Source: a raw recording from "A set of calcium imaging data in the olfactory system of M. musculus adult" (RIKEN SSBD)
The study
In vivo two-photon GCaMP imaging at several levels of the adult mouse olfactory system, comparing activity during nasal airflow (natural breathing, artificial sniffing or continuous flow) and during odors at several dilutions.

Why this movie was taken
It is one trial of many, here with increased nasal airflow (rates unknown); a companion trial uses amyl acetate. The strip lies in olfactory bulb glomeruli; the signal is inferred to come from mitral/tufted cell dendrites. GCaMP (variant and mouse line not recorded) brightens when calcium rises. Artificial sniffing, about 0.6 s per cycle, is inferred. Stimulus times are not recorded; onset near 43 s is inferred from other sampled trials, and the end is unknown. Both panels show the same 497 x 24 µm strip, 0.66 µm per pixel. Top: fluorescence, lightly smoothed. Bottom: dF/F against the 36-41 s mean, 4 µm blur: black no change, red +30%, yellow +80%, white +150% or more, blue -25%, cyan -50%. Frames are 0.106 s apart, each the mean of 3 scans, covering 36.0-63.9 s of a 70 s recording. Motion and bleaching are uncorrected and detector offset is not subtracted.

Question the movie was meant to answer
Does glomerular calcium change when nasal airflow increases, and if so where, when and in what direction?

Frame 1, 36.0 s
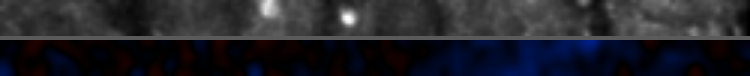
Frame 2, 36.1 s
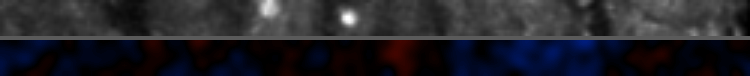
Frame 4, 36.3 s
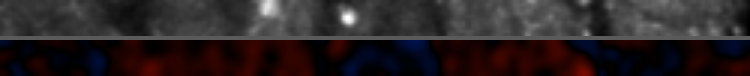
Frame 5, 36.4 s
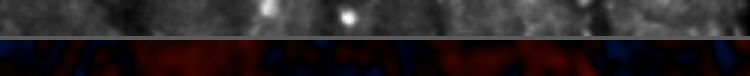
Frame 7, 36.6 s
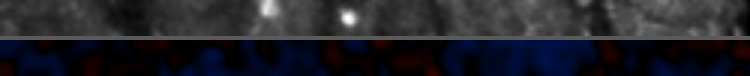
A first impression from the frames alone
Stronger flow adds a sustained calcium level and leaves the per-sniff pulse unchanged. Seen: the swing of about 9-10 points every 0.60 s is the same before, during and late in the response, while the level beneath it jumps by about 14% for the first two seconds. The kymograph shows alternating bands of similar contrast on a raised floor. Inference: simply scaling up each inhalation's glutamate pulse should enlarge both. Flow may instead drive receptor neurons through the whole cycle (tonic mechanical or trace-odor drive), or presynaptic gain control may hold the pulse constant. Sensor slowness, saturation or a fixed movement component in the swing are alternatives.

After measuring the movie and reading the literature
Airflow raises one glomerulus's calcium more than its pulse
When air was drawn faster through one mouse's nose, one odor-processing unit brightened quickly and then mostly faded back while its small calcium pulse with each artificial sniff grew only about 10%, but two neighbouring units that also brightened showed clearly larger pulses.

What decides this finding could not be tested: the resting floor and detector offset are unknown, receptor axons were not imaged, nasal pressure is absent, and there is one flow trial. The report therefore supports a pattern in one glomerulus, not a mechanism.

Each artificial sniff gives a calcium pulse in the presumed mitral/tufted dendrites. In the main glomerulus, faster flow lifts the mean by about 14 points at 44.2-46 s; it halves within about two seconds, is near +2 by 52-56 s, and drops eight points near 56.3 s, probably as the extra flow stops. "Sustained" is thus only partly right. The 0.600 s swing is 9.5 points before, 10.9 early, 9.6 at 46.2-50 s and 8.3 after. In the gray panel it grows 9% (CI 2-17%, nine cycles), and pulse follows level across cycles. "Nearly constant" is fair; "unchanged" is too strong. An injected 1.3-fold growth would have been seen.

The pattern holds in 1 of 3 responding glomeruli. The neighbour at x 245-312 enlarges its pulse 1.40-fold (CI 1.10-1.77), and the irregular one at x 160-240 about 1.66-fold. The main pulse also arrives about 35 ms later during early flow and returns after OFF; without the pump's timing this may be delivery. Movement, clipping and frame averaging do not account for the result.

A slow linear sensor would scale level and pulse together. Extra drive across the cycle, with gain control, is my preferred account, but at about 40%. The 7-14% pulse growth is also close to multiplication by total brightness, and a compressive sensor or altered flow waveform remain open. The odor trial, where level and pulse fall together, shows that the pulse can change, but its slope belongs to a suppressive stimulus and is a weak yardstick.

The idea has precedent. In rats, tonic and phasic odor responses depend on flow rate and inspiration volume respectively (PMC3398873); with clean air, flow rate did not significantly change slow LFP amplitude, while low flow lowered mitral/tufted firing (PMC3027679). What is left is a single-glomerulus calcium example without added odor, in a trial the likely but unread source probably plots. Receptor-terminal imaging with logged nasal pressure at several flow rates would settle it.

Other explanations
1. Simple scaling on a large unseen floor, or brightness multiplication (about 25%). For: 7-14% growth with a 14-point rise; ratio nearly constant. Against: a plain scaling account needs the pulse to follow the much larger OFF/odor slope; untestable without the floor.

2. Compressive transfer, sensor or response ceiling (about 20%). For: swing shrinks when level falls and barely grows when it rises; delayed rise. Against: level climbs beyond the normal pulse peak; a neighbour's pulse grows at a similar level jump.

3. Delivery: extra steady flow or a changed sniff waveform (about 12%). For: 35 ms lag during flow. Against: nothing recorded to test it.

4. Movement or focus (under 3%). Against: tiny shifts, swing confined to some glomeruli.

5. Bleaching or drift: not the ON or OFF step; may add a few points of slow decline, since the right-hand glomerulus falls 3-4 gray %.

6. Processing: frame averaging (0.106 s) damps the swing by about 5% equally throughout (calculation); blur and colour coding are fixed and unclipped, so they should not create the dissociation. Offset left in dF/F shrinks percentages of level and pulse alike. The 36.0-63.9 s excerpt hides recovery and slow baseline.

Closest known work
Nearest opened: PMC3398873 (passages). Rat voltage-dye imaging with artificial sniffing: odor responses have a tonic part and a sniff-locked phasic part; tonic depends on flow rate, phasic mainly on inspiration volume and less on flow. Same: level and pulse depend differently on flow. Differs: odor present, rat, voltage dye; at 2 Hz flow had little effect on tonic.

PMC3027679 (passages): rat, deodorised air. Flow rate did not significantly change slow LFP amplitude; mitral/tufted firing was lower at low than basal flow. Differs: electrophysiology, not single glomeruli.

PMC13116878 (passages): basal glomerular calcium depends on nasal airflow in awake mice; no sniff-pulse analysis in the passages read.

PMC7378796 (passages): sniff-locking visible in GCaMP6f; reports that Iwata 2017 described a phase advance with increased frequency of airflow.

PMC6597857, PMC6306510: search openings only, not opened.

Left as possibly new: a single-glomerulus calcium example without added odor, differing between neighbours, in one trial.

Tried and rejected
Motion as source of the swing: rejected. Repeated frames and clipping: rejected. Linear sensor slowness as whole explanation: rejected by calculation. Strictly unchanged pulse: rejected in the gray panel (1.09, CI 1.02-1.17). A rule for all responding glomeruli: rejected, 2 of 3 grow. Sniff-period change behind the lag: fitted periods 0.601, 0.6005, 0.5985 s, and the lag reverses after OFF. My earlier statement that the odor trial's lag is similar is narrowed: it is larger, 33±5 deg against 21±4 deg.

